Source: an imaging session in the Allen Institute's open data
# Rewarded for doing little: a quiet motor cortex neuron and its lick-timed neighbours

For 21 minutes, one neuron in a mouse's motor cortex was wired to a water spout. The brighter the cell glowed, the faster the spout slid towards the mouth. The spout arrived on 88 of 96 trials, and it kept arriving while the link was made five times weaker. It looks like a neuron learning fast.

The neuron did almost nothing that could be detected. It produced about one clear calcium transient a minute, no more often during trials than between them. The spout was carried by the cell's resting glow and by measurement noise. In effect, the mouse watched water approach on a slowly changing schedule.

That accident gives a glimpse of the upper layers of motor cortex in one mouse whose reward came nearly free. The sampled cells showed no response to the start tone, and their clearest activity came with the one act that still mattered, licking. Six of 22 became active in two quick steps as bouts of licks began. Five others joined in, more weakly, during drinking. Three of the six tripled their responses or more over the session, although they had no control over the spout.

## The circuit and the experiment

Excitatory neurons in layer 2/3 of motor cortex receive input from sensory cortex and thalamus, excite one another, and drive the deeper neurons that project to brainstem and spinal cord. A brain-computer interface tests how flexible they are, because the experimenter decides exactly which cell, the conditioned neuron, earns reward.

Other work shows what usually follows. In this task the conditioned neuron, picked for its weak response at the start of trials, roughly doubles its response within 40 trials. Most of its neighbours change little, and brief bursts move the spout mainly in the last second before reward (Daie and colleagues, 2026, preprint).

Here, 22 hand-picked cells were imaged 58 times a second, 150 micrometres deep in the primary motor cortex of a ten-month-old female mouse. The Camk2a driver labels excitatory neurons. They carried the calcium indicator GCaMP8s tethered to ribosomes, a design that confines the signal to the cell body at some cost in brightness (Grødem and colleagues, 2023). The mouse's earlier training is unknown.

Each trial began with the spout withdrawing by 7 millimetres, followed by a tone. Whenever the conditioned neuron's brightness exceeded a fixed threshold, the spout advanced at a speed proportional to the excess, following the cell with a delay of about 40 milliseconds. If it arrived within ten seconds, a lick in the next two released water. The next trial waited until the cell's signal had stayed low for a fifth of a second, so the gap between trials, typically 6 seconds, stretched to as much as 40 when the cell was bright.

The gain, meaning spout speed per unit of brightness, was raised after two trials and then cut in four steps to 19% of that level. The mouse collected 84 rewards.

Response sizes below are percentage changes in fluorescence. A transient is a brief rise of at least 30%, probably a burst of spikes. A lick bout begins with the first tongue contact after a pause of at least 1.5 seconds.

## The conditioned neuron did not earn the rewards

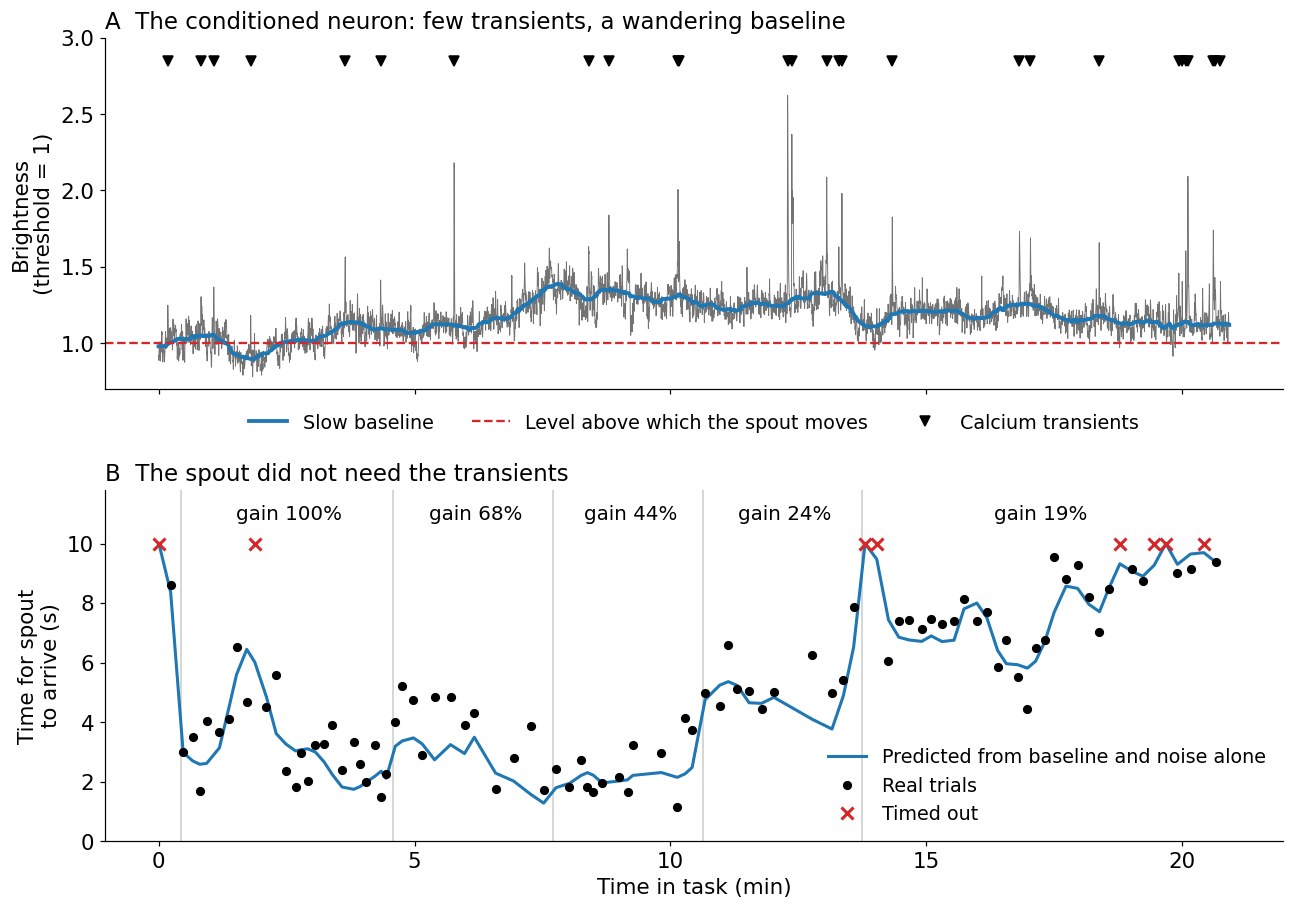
The conditioned neuron was alive and capable of large signals: its biggest transients doubled its brightness. But it produced only 27, or 1.3 a minute, against 1.7 for the median cell and 8.5 for the busiest. Eleven fell inside trials, just what chance predicts, since trials filled 41% of the time. Only 10 of the 88 successful trials contained one. The largest came 11 seconds after a trial had ended, when it could move nothing.

Together the transients supplied about 4% of the drive to the spout. Replaying the cell's recorded brightness through the rules of the task gives 90 successes, close to the real 88. Replaying it with the transients erased also gives 90.

Smaller, undetected events are unlikely to hide a trial-timed effort, because the cell, like most of its neighbours, was 1 to 1.5% dimmer during trials than between them. It did brighten by 2.3% in the second before reward. However, many cells brightened slightly at that moment, and only an insignificant 0.5% was the conditioned neuron's own.

One session cannot show why the cell failed to learn, but a reasonable guess is that there was little to learn from. Reinforcement can strengthen a pattern of activity only if outcomes are better with the pattern than without it. Here nearly every trial paid either way.

## A wandering baseline moved the spout

The cell's slow baseline lay 10% below threshold in the second minute and 39% above it in the eighth. It then stayed above threshold to the end. On top of it, single images fluctuated by about 19% from noise. Because upward fluctuations advanced the spout and downward ones did not pull it back, noise acted as a ratchet.

A simulated cell with this baseline, random noise and no transients succeeds on 93 of 96 trials. It predicts the real arrival times with a typical error of 0.6 seconds (correlation 0.94, or 0.78 within periods of constant gain). Without noise it succeeds on 68. With the baseline held at its first-minute level, the real cell would have succeeded on only one of the last 44 trials, instead of 38. Arrival took about 3 seconds early in the session and 8 seconds at the lowest gain, so the cell did not make up for the harder task.

Could the baseline itself be a learned, steady increase in firing? One fact points that way: between the first minute and minutes seven to ten, the conditioned neuron brightened more than any other cell, by 28%. Several point away. A cell with no control over the spout brightened by 27%, three cells followed much the same slow course (correlations near 0.75), and others dimmed by up to 18%. The conditioned neuron had already been 14% above threshold while the mouse rested before the task. Its baseline also sagged late in the session, when it was most needed.

A small shift of focus or a change in overlying blood vessels is the more probable cause. The tissue crept about 3 micrometres sideways over the session. And in two-photon imaging, blood alone is known to produce changes as large as the average responses of activity indicators, though far smaller than their peaks (Yogesh and colleagues, 2025). This recording cannot exclude a slow change in the cell's own calcium.

## Six cells marked the start of licking, and none answered the tone

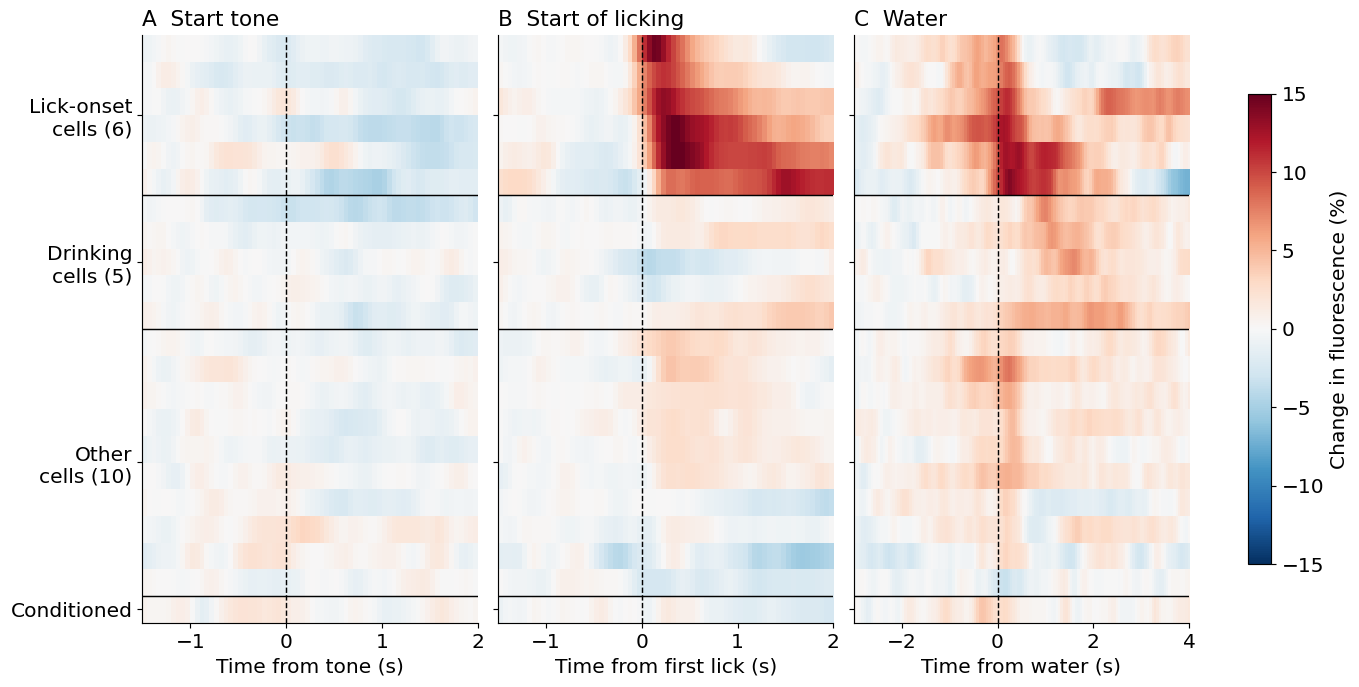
Each row in the figure is one cell's average response. No cell brightened reliably after the tone or as the spout withdrew. On trials set aside for testing, the whole population distinguished the moment after the tone from the moment before no better than a coin toss (0.49, on a scale where 0.5 is chance and 1 is perfect). The same cells identified the start of a lick bout at 0.89.

Six cells, 27% of the sample, carried the large responses. They brightened by 6 to 12% over the first 0.6 seconds of a bout, averaged across 134 bouts. The same six came out on top in odd-numbered and even-numbered bouts. Six more rose by 2 to 3%, but in five of those the rise could be explained by a faint signal shared across the field, which may be background from surrounding tissue.

Licking does move the brain, here by about 1.5 micrometres. Five of the six cells kept about 80% or more of their response once this motion, measured only once a second, was allowed for. The sixth kept little, so its link to licking is the least secure. Even in these cells the link was loose: licking predicted only 1 to 10% of their moment-to-moment variation. Adding the tone, the spout's travel and the water did not improve that prediction on average.

The silence at the tone is notable, because many neurons respond to the start cue in other sessions of this task (Daie and colleagues, 2026). It may reflect the small, hand-picked sample. It also fits the mouse's situation, since the tone called for no action and was a poor clock. As the spout slowed, the first lick slid from about 2.3 to 6.4 seconds after the tone. It typically landed 0.6 seconds before the spout arrived, with 1.5 millimetres still to go, although licks at a more distant spout would have gone undetected.

## The lick cells came on in two steps

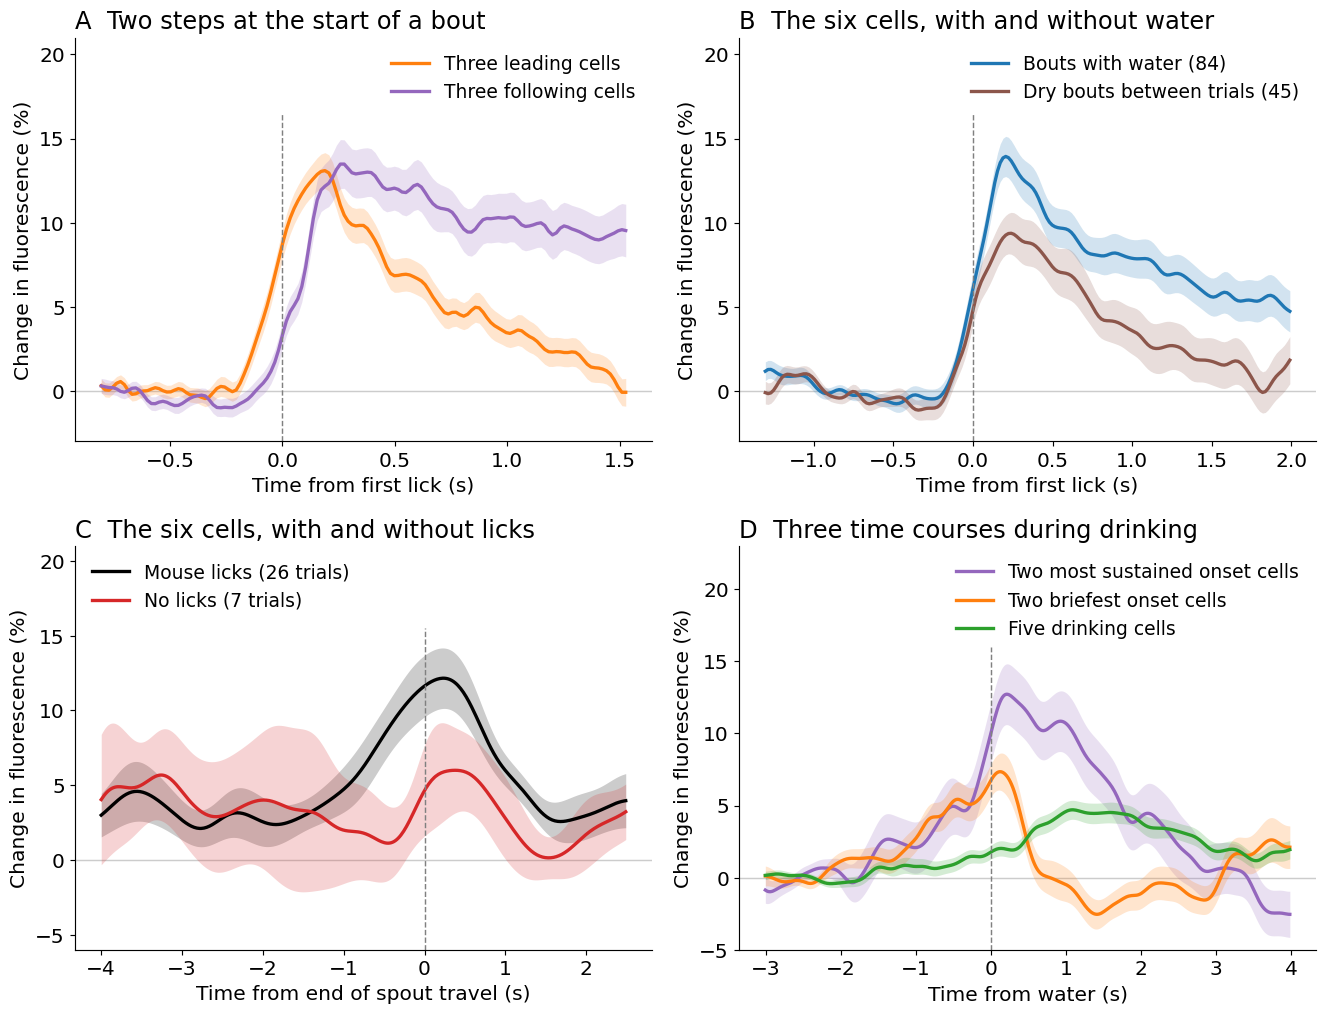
Three of the six cells led (panel A; shading shows standard errors). They reached half their peak about 45, 35 and 5 milliseconds before the tongue first touched the spout, each time uncertain by a few tens of milliseconds. The other three reached half their peak 65, 95 and 115 milliseconds after contact, although two of them were already rising as the tongue landed. The gap between the groups was about 120 milliseconds (95% interval 80 to 180), somewhat less than one lick cycle. It held in odd and even bouts and in both halves of the session, though one leader came late in bouts without water.

The cells that started first also stopped first. The leaders had fallen to half their peak by 0.4 to 0.9 seconds, and the followers took from 1.2 to 2 seconds or more. One to two seconds into a rewarded bout, the mouse was still licking five times a second. By then the two briefest cells were back within 3% of their starting level, while the two most sustained were still up by 11 and 15%. So some cells signal that licking has begun, and others that it continues.

Water was not required (panel B). In 45 dry bouts between trials, with the spout parked at the mouth, the six cells rose by 8.4%, against 11.5% in rewarded bouts. The opposite test was less decisive (panel C). On seven late trials the spout approached and the mouse never licked. The cells rose by about 3% around the end of its travel, against 10% on comparable trials with licks. But two of the seven trials had full-sized responses, and the difference is borderline. The mouse may have moved its face or paws without touching the spout.

Because calcium signals lag spikes, the leaders were probably firing before contact, so touch on the tongue is unlikely to be their trigger. They may receive a copy of the command that starts a bout, or take part in the postural adjustment that accompanies it. The followers could be driven by the leaders or by feedback from the moving jaw and tongue. These are guesses: the tongue starts moving before it makes contact, and an order of activation does not establish a connection.

## Drinking recruited additional cells

After water arrived, the mix of active cells shifted (panel D). Five cells that had barely responded or had dimmed at the start of bouts brightened by 2.5 to 5.4%, peaking between 1.0 and 2.2 seconds after the water. They showed no such rise in dry bouts, which were much shorter. The two most sustained onset cells stayed on through this period, up by 7 to 8%, more than any of the five.

The two briefest onset cells dropped by about 6% from their level just before the water. That was mostly their usual fading, since they fell at least as quickly in dry bouts.

Two of the five drinking cells clearly fired more. The period from 0.3 to 2.5 seconds after water made up 15% of the session, yet it held 15 of one cell's 29 transients and 9 of another's 18. A third showed a marginal excess, with 12 of 47. The remaining two showed only a smooth swell that partly tracked brain motion, and it may be optical.

Neurons in motor cortex are known to respond to reward (Lee and colleagues, 2022), but these cells need not be reporting its value. Licking sped up from about five to seven a second when water was present, and swallowing presumably began. Water added nothing to the prediction of their activity once the licks were known, although water and long, fast licking went together too closely to be separated well. A switch from reaching for the spout to consuming from it is the simpler reading.

Suppression was slight. Two cells, one of them a leading onset cell, sank about 3% below their earlier level during drinking, but this was reliable only relative to the shared background. Three cells dimmed by 1.5 to 3.5% as bouts began, and two of those were drinking cells. Inhibition through local interneurons could produce such dips. So could small movements of the tissue, and no interneurons were recorded.

## The responses that grew belonged to other cells

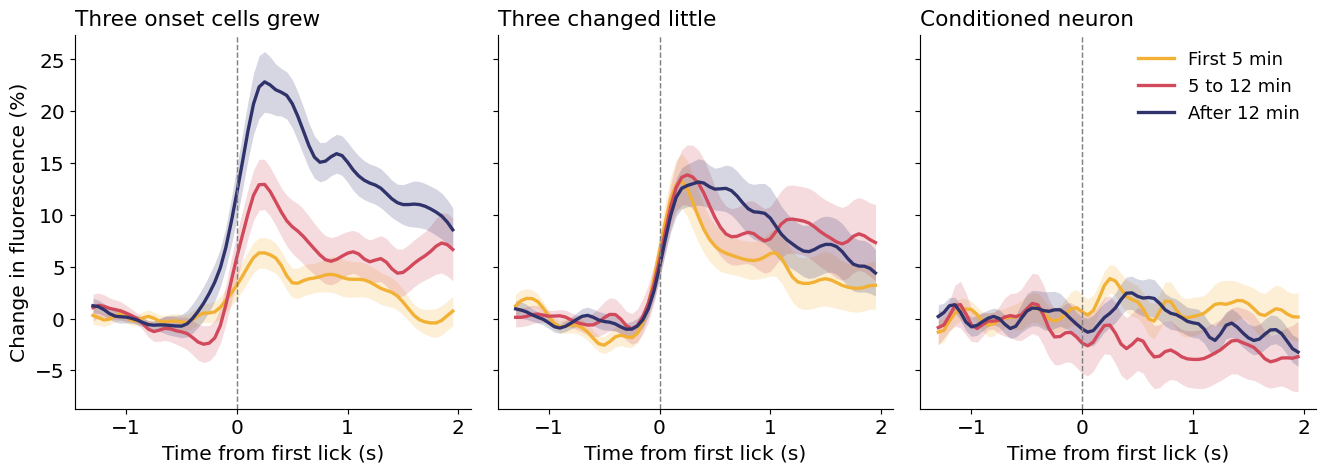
While the conditioned neuron stayed flat, three onset cells changed markedly. From the first five minutes to the period after the twelfth, their responses at the start of rewarded bouts grew from 6 to 20%, from 5 to 16%, and from about 4 to 25%. A fourth, weakly responding cell grew too. The other three onset cells showed no reliable trend, and the growth survived removal of the shared background, which argues against a general rise in signal strength. The conditioned neuron's response was 2% early and 1% late.

Behaviour changed over the same period. The pause before a rewarded bout lengthened from about 4 to 9 seconds, and licking between trials nearly disappeared. Half or more of each cell's growth remained after allowing for pause length, trial length and the number of licks at the start of the bout. Brain motion during licking, coarsely measured, grew two- to threefold as well. Allowing for it trimmed the growth in one cell and left it intact in the other two.

There are reasons not to call this synaptic learning. The cell that grew most became more active at other times too: away from the start of bouts, its transients rose from 1.5 to 5.5 a minute. It also became 29% brighter at baseline, so it may have become more excitable or drifted into better focus. In another, about a third of the growth came from becoming quieter before the lick. Dry bouts, nearly all of which came in the first twelve minutes, showed a trend in only one of the three.

One guess is that the mouse moved more forcefully late in the session and these cells reported it. Its tongue was not reaching further, however: the first lick met the spout with 1.8 millimetres to go early on and 1.3 later. It is also possible that reward strengthened some of the cells that were regularly active just before it. The onset cells were often in that position, and the conditioned neuron was not.

## Some cells stood outside the task

Four of the 22 cells showed no reliable change at the tone, at the start of licking or during drinking. With the shared background discounted, the count was about seven. One of the four was the conditioned neuron. Another was among the busiest in the field, with 107 transients during the task, and was the most active of all during the rest beforehand.

This busy cell fired most when the tongue was idle. The mouse made three pauses in licking longer than 20 seconds, about two minutes in all. The last ran to the end of the session, while the spout arrived three more times and was ignored. During these pauses the cell's rate doubled, from 4.6 to 9.4 transients a minute. The same held in 37 shorter pauses of 8 to 20 seconds, with 7.4 transients a minute against 3.2 outside any such pause. It may follow some state or movement that appears when licking stops, such as grooming or shifting posture.

The conditioned neuron's rate also rose in the three long pauses, from 1.0 to 4.2 a minute, but it did not rise in the shorter ones. One long pause fell in a wait that the cell's own brightness was prolonging. So there is no good evidence that it shared this preference.

## What the session shows

In this one mouse, a small sample of layer 2/3 excitatory neurons covered a simple act with overlapping responses: brief activity at the launch of licking, longer activity as it continued, and weaker activity in further cells during drinking. Some of those responses grew severalfold within 20 minutes. The neuron that was wired to the spout took no measurable part in any of it. Its 92% success rate came from baseline and noise, and its lack of change is what one would expect if a neuron is reinforced only when its firing makes a difference to the outcome.

